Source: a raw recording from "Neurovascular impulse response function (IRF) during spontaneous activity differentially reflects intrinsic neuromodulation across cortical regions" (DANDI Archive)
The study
The authors image the dorsal cortex of awake, head-fixed mice wide-field during spontaneous activity, recording neuronal calcium, a neuromodulator (norepinephrine or acetylcholine) and hemoglobin together, with pupil, whisking and body movement. They ask whether the coupling between neuronal activity and blood vessels depends on neuromodulation and arousal, and how it differs across cortical regions.

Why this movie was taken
It is one run of many, not chosen for its content, so it may be uneventful. Female Thy1-jRGECO1a mouse with GRAB-NE; no stimulus. One hemisphere, front up, midline at left; single cells not resolved. Four simultaneous panels, same field, brighter meaning more, left to right: calcium (jRGECO1a dF/F), norepinephrine (GRAB-NE dF/F), total hemoglobin change (blood volume), deoxyhemoglobin change. 188 frames, 0 to 56.1 s, each averaging three 10 Hz frames (0.3 s). Smoothed; contrast fixed within each panel; black is outside the brain mask; motion and bleaching uncorrected; scale not recorded. Vessel outlines or dimming in panels 1-2 can be artefacts. Pupil (fraction of eye diameter): 0.24-0.26 until about 18 s, 0.33-0.36 until about 29 s, then gradually back to about 0.26. Whisking is low, somewhat higher after about 20 s.

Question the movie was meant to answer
How do calcium, norepinephrine and the two hemoglobin signals vary over time and across the cortex, and how do they relate to each other and to pupil size?

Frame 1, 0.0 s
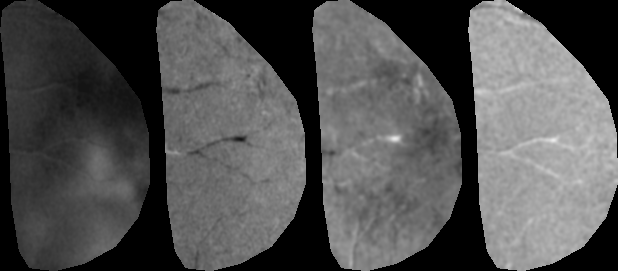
The dorsal cortex of this awake mouse is a sheet of excitatory neurons fed by pial arteries and drained by veins, with noradrenergic axons from the locus coeruleus spread through it. Thy1-driven jRGECO1a reports summed calcium, mostly from pyramidal cells and their processes, and GRAB-NE reports extracellular norepinephrine. Active neurons normally dilate nearby arterioles within a second or two; the extra flow raises total hemoglobin and washes out deoxyhemoglobin. Norepinephrine, which rises with arousal, can both change neuronal excitability and constrict vessels, so the run tests whether this coupling shifts with brain state.

The mouse starts in a low-arousal state, with a small pupil and little whisking. Its neurons are unevenly active: calcium is higher in a patchy posterolateral territory, probably including barrel or neighbouring sensory cortex, and low in anterolateral cortex. Norepinephrine is nearly uniform, so no regional release is evident. Blood volume is modestly lower laterally and does not mirror the calcium patches, as expected if vessels lag behind neurons. Deoxyhemoglobin is fairly high throughout and highest along branching vessels, probably draining veins. The same vessels look dark in GRAB-NE, most likely because of residual hemoglobin absorption or motion, rather than local norepinephrine loss.

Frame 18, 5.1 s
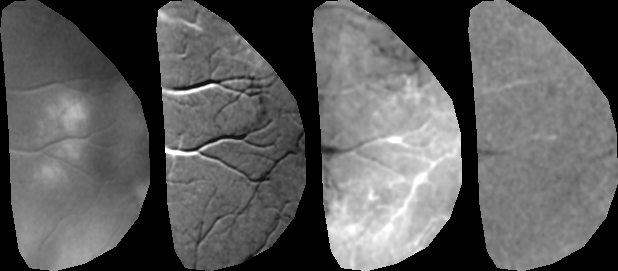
Neurons now fire together over more of the hemisphere: after weak, shifting lateral and posterior activity, calcium rises broadly from about 4.5 to 5.1 s, most in posterior cortex, with separate patches in medial-central cortex, probably limb sensorimotor areas. GRAB-NE shows paired bright and dark vessel edges at that moment, so the brain shifted. A brief body movement could explain both, but the pupil stays small and norepinephrine shows no clear widespread release.

The vessels swing repeatedly: blood volume is low at 0.6 s, high at 1.5-1.8 s, low at 3.3 s and climbing again by 5.1 s, while deoxyhemoglobin does roughly the opposite about 0.3 s later, as expected when arterioles dilate and flush in oxygenated blood. A branch entering from the lateral edge goes from dark to bright in total hemoglobin, so it is probably an artery that narrowed and then dilated. The latest filling begins in posterior cortex at about 4 s, before the broad calcium rise, so it probably reflects spontaneous vasomotion or earlier activity; the posterior firing may then reinforce it. GRAB-NE dims anteriorly at 1.8 s and recovers by 3.3 s, mirroring blood volume, so hemoglobin absorption probably contributes.

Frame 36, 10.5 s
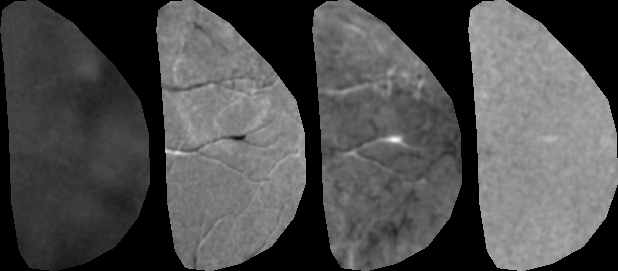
The cortex passes through a posterior wave of activity and then a brief broad burst, with the vessels still swinging. The medial-central neurons quieten within about a second of 5.1 s, and calcium next rises along the lateral edge at 6.0 s and in posterior cortex, strongest at 6.3 s and lasting to about 7.8 s. It is low almost everywhere by 8.7 s, then both medial-central lobes and posterior cortex fire together at 9.0 s and fade within about 0.6 s, leaving small anterolateral and posterolateral patches.

Blood volume fills the whole hemisphere at 5.4 s, and deoxyhemoglobin reaches its low at 5.7-6.0 s, most sharply in the veins. The filling had begun before the activation at 5.1 s, so neurons can only have added to it. Posterior vessels stay full from 7.5 to 8.7 s while the rest of the cortex is near its starting level, probably local hyperemia from the posterior wave. A small, broad filling at 9.6 s follows the 9.0 s burst. By 10.5 s blood volume is falling everywhere and deoxyhemoglobin is starting to climb; the lateral artery darkens, probably narrowing again.

GRAB-NE is dim at 6.0 s and brighter at 10.5 s, and a central vessel loop in it switches from dark to bright. With the pupil still small, this strengthens the case for residual hemoglobin absorption over norepinephrine release.

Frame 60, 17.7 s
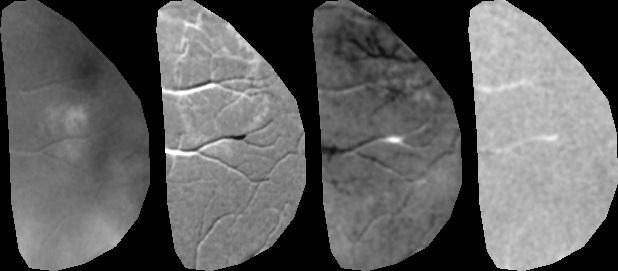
Activity keeps recruiting different cortical areas while the vessels pulse. Neurons fire in anterolateral and posterolateral patches at 11.7 s, in central and posterior areas at 12.9 s, and along the lateral edge at 15.3 s. A strong posterolateral focus at 16.5-16.8 s gives way by 17.7 s to a small medial-central patch and a mild posterior rise, just before the recorded pupil dilation.

Blood volume is high near 12.0, 14.1 and 16.5 s and low between, across the hemisphere, one pulse about every 2-2.5 s. That breadth does not match the local patches and suggests a shared vascular rhythm or brain-wide drive. Deoxyhemoglobin mostly runs opposite, though veins are also high at 11.7 s. By 17.7 s branching anterior vessels have darkened in total hemoglobin, probably arteries constricting.

GRAB-NE rises at each low in blood volume, as absorption predicts. The step between 17.4 and 17.7 s is different: GRAB-NE jumps by almost 1% while blood volume barely changes, so absorption alone cannot produce it. Vessel edges show that the brain moves then, which may contribute, but an arousal-linked norepinephrine rise is now plausible.

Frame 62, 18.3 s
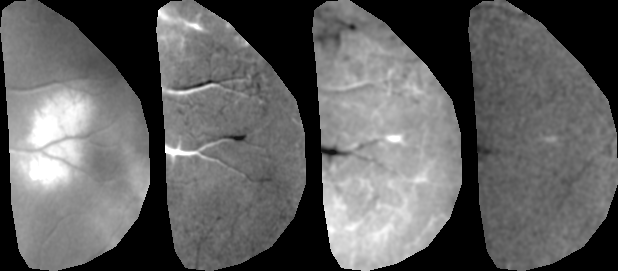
Neurons in medial-central cortex fire in a strong, synchronised burst as the recorded pupil dilation begins. The small patch at 17.7 s was only the onset: jRGECO1a spreads and intensifies by 18.0 s and forms two bright lobes across a vessel by 18.3 s. These are probably forelimb and hindlimb sensorimotor areas, and persistent paired vessel edges in GRAB-NE suggest movement, though posture is not visible.

Vessels refill within the same 0.6 s. Blood volume rises first posteriorly, then nearly everywhere, with the anteromedial tip last, while deoxyhemoglobin falls almost uniformly. This is too early and too widespread to be a response to the burst, so it is probably the next vascular pulse, or a response to earlier posterior activity or a brain-wide arousal signal.

GRAB-NE dims as blood volume rises, so absorption contributes, but it only returns to near its starting level at 18.3 s, whereas equal or smaller fillings at 12.0 and 16.5 s pushed it about 1% below. Norepinephrine release is a likely reason for that difference; brain movement and slight bleed-through from the intense calcium signal could also add to it.

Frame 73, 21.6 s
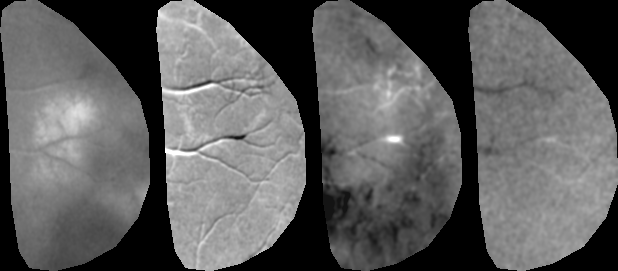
The medial-central sensorimotor burst peaks and fades, and the vessels feeding it now show a local response. jRGECO1a is brightest and widest at 19.2-19.5 s, then falls sharply by 20.4 s. The anterior lobe keeps firing, flickering up at 20.7 s, and both lobes return more weakly at 21.6 s, while posterior neurons quieten. The hemisphere-wide vascular pulse crests at 18.6-18.9 s: branching arteries fill and deoxyhemoglobin drops more steeply than at any earlier time, lingering low in the veins as oxygenated blood drains. Posterior blood volume falls from about 19.5 s and collapses by 21.6 s, but central and anterolateral arteries stay full until about 21.0 s, 1.5 s after the calcium peak. That fits functional hyperemia superimposed on the widespread pulse.

GRAB-NE dims along the filling arteries, as hemoglobin absorption predicts. The tissue signal tells a different story: at 18.6-18.9 s it dips only slightly below its starting level, although similarly large fillings at 1.8 and 5.4 s drove it about 1.5% lower. It then rises by 21.6 s more evenly than the strongly posterior blood-volume loss. With the pupil dilated, real norepinephrine release probably explains much of this, although calcium bleed-through and movement may inflate it during the burst. Norepinephrine could be helping constrict vessels where neurons are quiet, though falling posterior activity alone might suffice.

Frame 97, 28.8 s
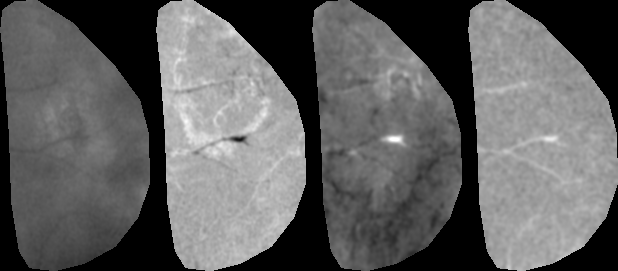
The sensorimotor cortex fires in repeated bursts while the mouse stays aroused, and its vessels answer locally although the hemisphere as a whole stays constricted. These neurons quieten by 22.5 s, burst in both lobes at 23.1-23.4 s, fade by 24.3 s, then fire again from 24.9 to 27.6 s, strongest at 25.8 and 26.7 s and reaching anterolateral cortex by 27.3 s. By 28.8 s they are only faintly active.

Median blood volume is near or below its starting level throughout, lowest at 23.1, 25.8 and 27.3 s; anterior branches are dark in total hemoglobin at 22.8 s and the lateral artery stays dark. Yet sensorimotor blood volume stays above that of surrounding cortex and peaks at 24.3 and 26.7 s, each 0.9 s after a burst. That fits functional hyperemia riding on a widespread constriction. A brief flush at 26.4 s lowers deoxyhemoglobin, especially in veins, which are deoxygenated again by 28.8 s.

GRAB-NE stays raised and peaks at 27.3 s. It remains about 1.5-2% above what the same blood volume gave before the dilation, even at 24.3 s when blood volume is briefly back to its starting level and the burst has faded. Absorption cannot explain that even excess, so with the pupil dilated real norepinephrine release is likely; noradrenergic axons carry a state signal shared across dorsal cortex (PMC10238096). It may be helping constrict arteries outside active cortex, a role proposed from other work (PMC12516802), but this one episode cannot show cause.

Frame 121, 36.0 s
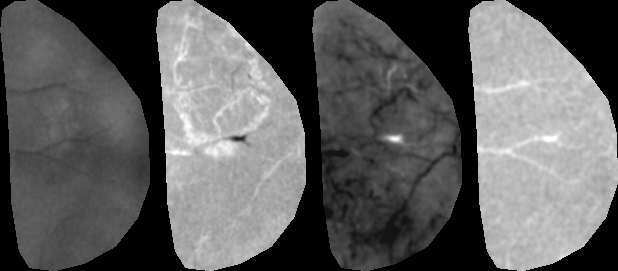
The sensorimotor cortex fires two more bursts as the recorded pupil narrows, and after the stronger one its vessels fill visibly. A small burst lights both lobes at 29.1 s and fades by 30.0 s. jRGECO1a then flares across both lobes within 0.3 s at 32.1 s, with a weaker rise over the rest of the hemisphere, decays unevenly through 33.6 s and is low by 34.8 s.

Arteries are dark and probably constricted at 31.2 s. Blood volume dips again at 32.7 s and then rises broadly to a peak at 33.6 s, 1.5 s after the burst, most beside the posterior lobe, fitting functional hyperemia on a wider vascular pulse. The lateral artery itself stays comparatively dark. Arteries narrow again by 34.8 s, but deoxyhemoglobin stays low until after that, then climbs, most clearly in veins, by 36.0 s, as expected when drainage lags arterial inflow.

GRAB-NE peaks near 30.9-31.2 s, with vessel edges showing brain movement, and dims during filling, so absorption contributes. It is still about 1.5% above its pre-dilation relation to blood volume in the first half of this interval, including quiet moments, and about 1.1% above by 36.0 s. Norepinephrine therefore probably remains raised but is falling with the pupil. The strong constriction at 36.0 s need not reflect norepinephrine alone.

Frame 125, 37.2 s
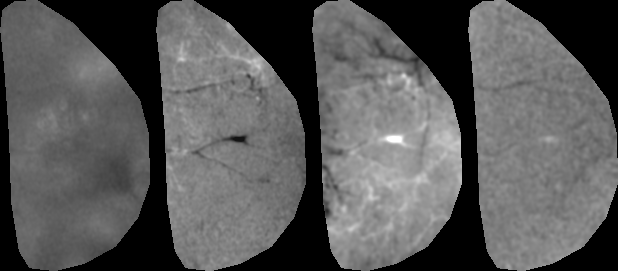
The vessels of the posterior and lateral cortex reopen within about a second, ending the strong constriction of 36.0 s. The lateral artery goes from dark to bright in total hemoglobin between 36.3 and 37.2 s, and fine posterior branches fill with it, while anterior and medial-edge arteries stay dark. Deoxyhemoglobin drops mainly after 36.6 s and lingers in the veins until 36.9 s, as expected when fresh arterial blood reaches the drainage last.

Neurons fire only in modest, shifting patches: posterolateral from 36.3 s, sensorimotor and anterior at 36.6 s, then anterolateral by 37.2 s. The refilling starts almost together with the first patch, too early for that activity to have triggered it, so this is probably another vasomotor swing that local firing may reinforce. Paired vessel edges at 36.3 s suggest a brief movement.

GRAB-NE dims as blood returns and its bright loops survive mainly anteriorly, where arteries remain dark. This supports hemoglobin absorption as the source of those loops; a real norepinephrine fall cannot be separated here.

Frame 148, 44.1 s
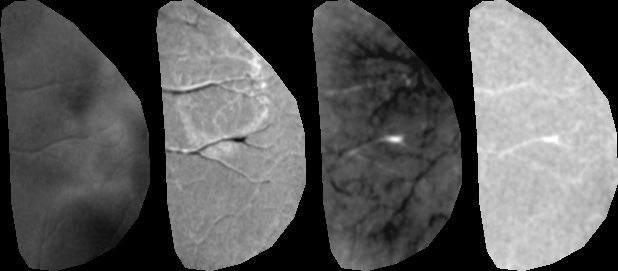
The arteries pass through two more cycles of narrowing and refilling, ending in a hemisphere-wide constriction, while posterior and then sensorimotor neurons fire strong bursts. Posterior cortex bursts at 37.5-37.8 s, fading by 38.4 s as an anterolateral patch fires. By 39.6 s the anterior vessels have narrowed and blood volume is low in central and lateral cortex, but posteromedial blood volume holds up to 39.0 s and falls last, fitting local hyperemia after the posterior burst.

Blood volume is high again by 40.8 s, with the lateral artery and its posterior branch bright, when only a small medial-central focus is active. Both sensorimotor lobes and posterior cortex fire at 41.7 s, so that burst cannot have caused the refill. Deoxyhemoglobin is lowest at 41.4-41.7 s, as expected if venous washout lags inflow, though strong vessel edges at 41.7 s indicate brain movement. By 42.6-42.9 s central and anterior cortex hold more blood than posterior cortex, about 1 s after the burst and probably in response to it, while posterior blood volume falls despite the activity there.

At 44.1 s arteries are dark throughout, veins are becoming deoxygenated, and calcium is modest and patchy in lateral and posterior-central cortex. GRAB-NE loops return over these emptied vessels, fitting reduced absorption. Since the pupil has nearly returned to its starting size, vasomotion may explain this constriction better than norepinephrine.

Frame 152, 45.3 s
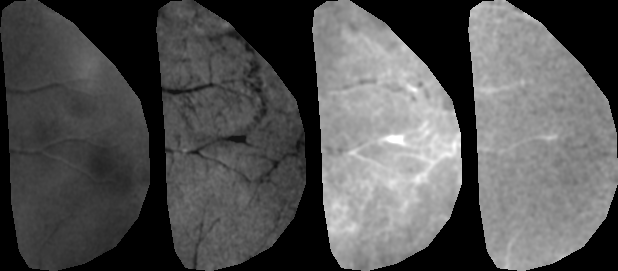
The constricted arteries reopen and the whole hemisphere refills within about 0.9 s while its neurons are mostly quiet, the clearest mismatch so far between calcium and blood volume. Lateral and posterior-central neurons are modestly active at 44.1 s, and a weak patch spanning sensorimotor and lateral cortex flickers at 44.4 s before fading by 44.7 s. Blood volume is already rising broadly by then, too soon and too widely for that patch to explain it alone, so vasomotion or a brain-wide drive is more likely.

The lateral artery goes from dark to bright in total hemoglobin by 45.3 s. Deoxyhemoglobin peaks in the veins at 44.4-44.7 s, probably reflecting slow flow during the constriction, then falls steeply as oxygenated blood washes through; only short venous segments stay high.

GRAB-NE dims everywhere as blood returns, and its bright loops turn dark along the same vessels. That reversal fits hemoglobin absorption, so the drop is not good evidence of norepinephrine clearance.

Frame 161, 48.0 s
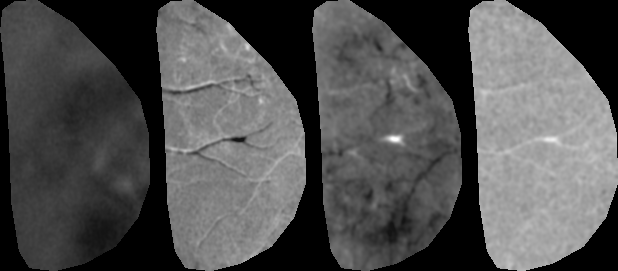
The refilled arteries narrow again within about two seconds, despite new sensorimotor firing. Anterolateral neurons fire at 45.6 s, as blood volume crests and deoxyhemoglobin falls further. At 46.2 s a compact medial-central focus fires, probably the anterior of the two sensorimotor lobes, with broader weak activity around it and strong vessel edges suggesting movement. It dims at 46.5 s, returns at 46.8 s with a weak hemisphere-wide rise, and fades through 47.4 s, when lateral neurons are active, leaving a small posterolateral patch at 48.0 s.

Blood volume drops furthest posteriorly by 46.8 s, and the lateral artery darkens from about 46.8-47.1 s. Central cortex keeps slightly more blood than its surroundings until about 47.4 s, perhaps because local hyperemia partly offsets the constriction, but by 48.0 s, 1.8 s after the first firing, it is low too. Veins draining central cortex stay full after the arteries darken and become deoxygenated by 48.0 s, consistent with slower flow.

GRAB-NE rises as blood leaves and brightens along the lateral artery. Absorption explains this well; with the pupil small and steady, vasomotion is the likelier driver than norepinephrine.

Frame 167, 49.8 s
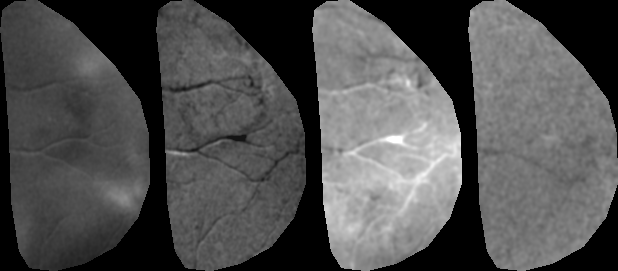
The cortex goes from constriction to a full refill in about 1.2 s, this time accompanied by posterolateral firing. Deoxyhemoglobin jumps everywhere at 48.6 s and is highest in veins through 48.9 s, fitting slow flow before the arteries reopen; strong vessel edges in GRAB-NE suggest movement may exaggerate the jump.

Posterolateral neurons stir at 48.3 s and fire clearly by 48.9 s, joined by posteromedial and anterolateral patches at 49.2 s. Blood volume climbs from 48.9 s. Fine posterior vessels and tissue fill before the lateral artery turns bright at 49.5 s, perhaps because dilation starts in small arterioles and spreads upstream. Filling is strongest posterolaterally, so local hyperemia probably adds to the pulse, but its early onset and breadth still point to vasomotion or a shared drive.

By 49.8 s veins carry more blood yet little deoxyhemoglobin, the expected venous washout. GRAB-NE dims as blood returns, so absorption remains the simpler explanation.

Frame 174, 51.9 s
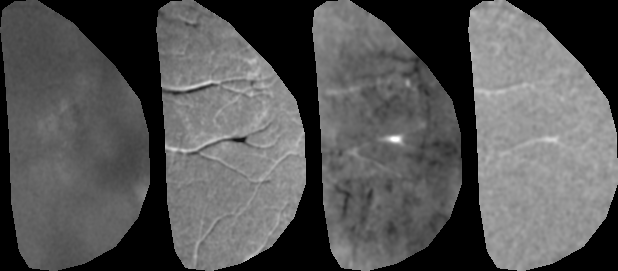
The vessels reverse from full to constricted over about 2 s, slowly at first and then abruptly. The lateral artery fades into the surrounding tissue by 51.0 s, while fine medial-posterior branches darken in total hemoglobin. Anterolateral branches follow at 51.3-51.6 s, when blood volume drops across most of the hemisphere.

The anterolateral and posterolateral firing of 49.8 s gives way to weak, broad calcium at 50.1-50.4 s. Central and small posterolateral patches return at 51.3 s. None of this sustains the filling: blood volume is low 1.2-1.5 s after the broad activation, so the vasomotor swing probably outweighs any local hyperemia.

Veins draining central cortex carry little deoxyhemoglobin through 50.1-51.0 s, then become deoxygenated by 51.9 s, fitting washout followed by slower flow. GRAB-NE rises as blood leaves and its vessels turn from dark to bright, which absorption again explains, with strong edges suggesting movement. With the pupil small or still narrowing, norepinephrine release is not needed to explain this constriction.

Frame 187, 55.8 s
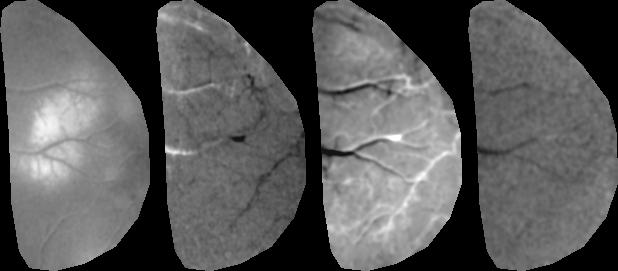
The cortex ends a long constriction with its strongest recent neuronal burst and a near-simultaneous refill. After a slight partial recovery of blood volume at 52.5-53.1 s, arteries narrow again. Veins grow steadily more deoxygenated through 54.6 s, as expected with slow flow, while neurons are quiet apart from a posterolateral focus at 54.0 s.

Small foci light in both sensorimotor lobes by 54.9 s, strengthen at 55.5 s and are intensely active by 55.8 s, with calcium raised across the hemisphere. Blood volume turns upward at the same time as those first foci and is clearly raised posterolaterally by 55.2 s, about 1.2 s after the posterolateral focus, so local hyperemia probably helps there. The lateral artery and most cortex fill by 55.8 s, too early and too widely for the sensorimotor burst alone; vasomotion or a shared drive fits better. Deoxyhemoglobin plunges, turning veins from high to low, though their low total hemoglobin near the midline may partly reflect brain movement.

GRAB-NE loops brighten during constriction, then tissue and arteries dim on refilling, again fitting absorption, which could mask real norepinephrine release.

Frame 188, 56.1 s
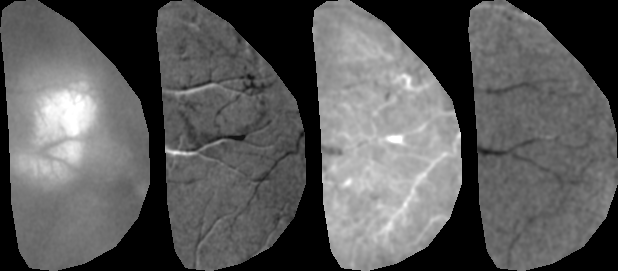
The sensorimotor burst is still moving through the cortex as the recording ends: jRGECO1a brightens strongly in the lateral part of the anterior lobe and spreads across the central vein into the lateral part of the posterior lobe, while the medial parts of both lobes already ease. Calcium also eases slightly in far anterior and posterior cortex, so the broad activation of 55.8 s is narrowing onto a shifting focus within these probable limb areas.

Arteries stay full and blood volume evens out over the hemisphere, with anterior and midline tissue catching up. The veins' dark total-hemoglobin bands nearly vanish within 0.3 s, too fast for real refilling, so the low venous volume seen at 55.8 s was mostly brain movement. Deoxyhemoglobin stays low, including along the veins, which supports genuine washout.

GRAB-NE tissue dims slightly further as blood volume rises while paired vessel edges spread, so no norepinephrine release can be read here. Any hyperemia driven by this burst would be expected about 1 s later, after the movie ends.

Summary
In this awake cortex, pyramidal neurons fire in shifting patches, arteries set blood inflow, and veins carry away deoxygenated blood. The mouse began in low arousal, with weak posterolateral calcium at 0.0 s and a brief broad burst at 9.0 s. Medial-central sensorimotor neurons, probably the limb areas, fired hard from 18.0 to about 20 s as the pupil dilated. They burst again at 21.6, 23.4, 25.8-27.6, 29.1, 32.1, 41.7 and, at the end, 55.8-56.1 s; posterior cortex burst on its own at 37.5 s.

Arteries narrowed and refilled every few seconds, usually across most of the hemisphere. Deoxyhemoglobin ran roughly opposite to blood volume, about 0.3 s later. Several refills began before or without a matching burst, most clearly at 44.4-45.3 s, so vasomotion or a shared brain-wide drive probably dominated them. Local hyperemia rode on top throughout. GRAB-NE carried two signals: fast swings that mirrored blood volume, and a slow rise and fall with the pupil.

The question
The movie answers much of this. Calcium is regional and bursty, whereas most hemoglobin change is shared by the whole hemisphere and does not follow hemisphere-wide calcium. Once the surrounding cortex is subtracted, sensorimotor blood volume follows sensorimotor calcium by 0.6-0.9 s (correlation about 0.8), and posterior cortex behaves the same way. This local coupling is present before, during and after the dilation. Similar local and global components, the global one tracking the pupil, are known from mouse visual cortex (PMC4922613).

The fast part of GRAB-NE falls and rises with blood volume at almost no lag, and vessels in it invert (48.0, 56.1 s), so it is mostly hemoglobin absorption. Allowing for that, GRAB-NE is about 1.3% higher from 18 to 21 s, nearly 2% at 24-29 s, and declines to about 0.4% after 44 s, tracking pupil size (correlation about 0.9). The same slow link appears in three other recordings, including another of this mouse. In other work noradrenergic axon activity tracks the pupil (PMC5105162). This is probably real norepinephrine, though calcium bleed-through and movement may inflate its onset: allowing for calcium too leaves little excess at 18-21 s but about 1% from 21 to 36 s.

During the dilation blood volume first rose, then stayed low from 21.6 to 36.9 s, with the lateral artery dark. That fits norepinephrine constricting vessels outside active cortex, but it is one episode, and brief constrictions just as deep occur with a small pupil.

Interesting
1. Blood volume peaks about every 2-5 s (for example 12.0, 14.1, 16.5 and 18.9 s), faster than the 0.05-0.25 Hz usually called vasomotion (PMC12361817) when the pulses are quickest. Arousal or movement might entrain the arteries. The repetition is clear, the cause uncertain. Compute spectra over the full run and compare them with arterial diameter, breathing and motion.

2. From 21.6 to 36.9 s the lateral artery stays dark, whereas its other dark spells last only a few seconds, yet sensorimotor cortex keeps about 0.8 uM more blood than its surroundings during the bursts up to 29 s. Norepinephrine might narrow vessels generally while local activity overrides it, as proposed elsewhere (PMC12516802). The contrast is clear, the mechanism is a guess. Align many dilations by pupil and test with adrenergic blockers.

3. A short segment on the central vein stays brighter than nearby tissue in total hemoglobin, and darker in GRAB-NE, in every frame, whether arteries are open or narrowed. It does not stand out on average in another recording of this mouse, so a fixed window defect is less likely; a slow-flow venous pocket or a baseline that drifted within this run could explain it. Its persistence is clear, its identity is not. Check raw reflectance over the whole run and measure flow by two-photon imaging.

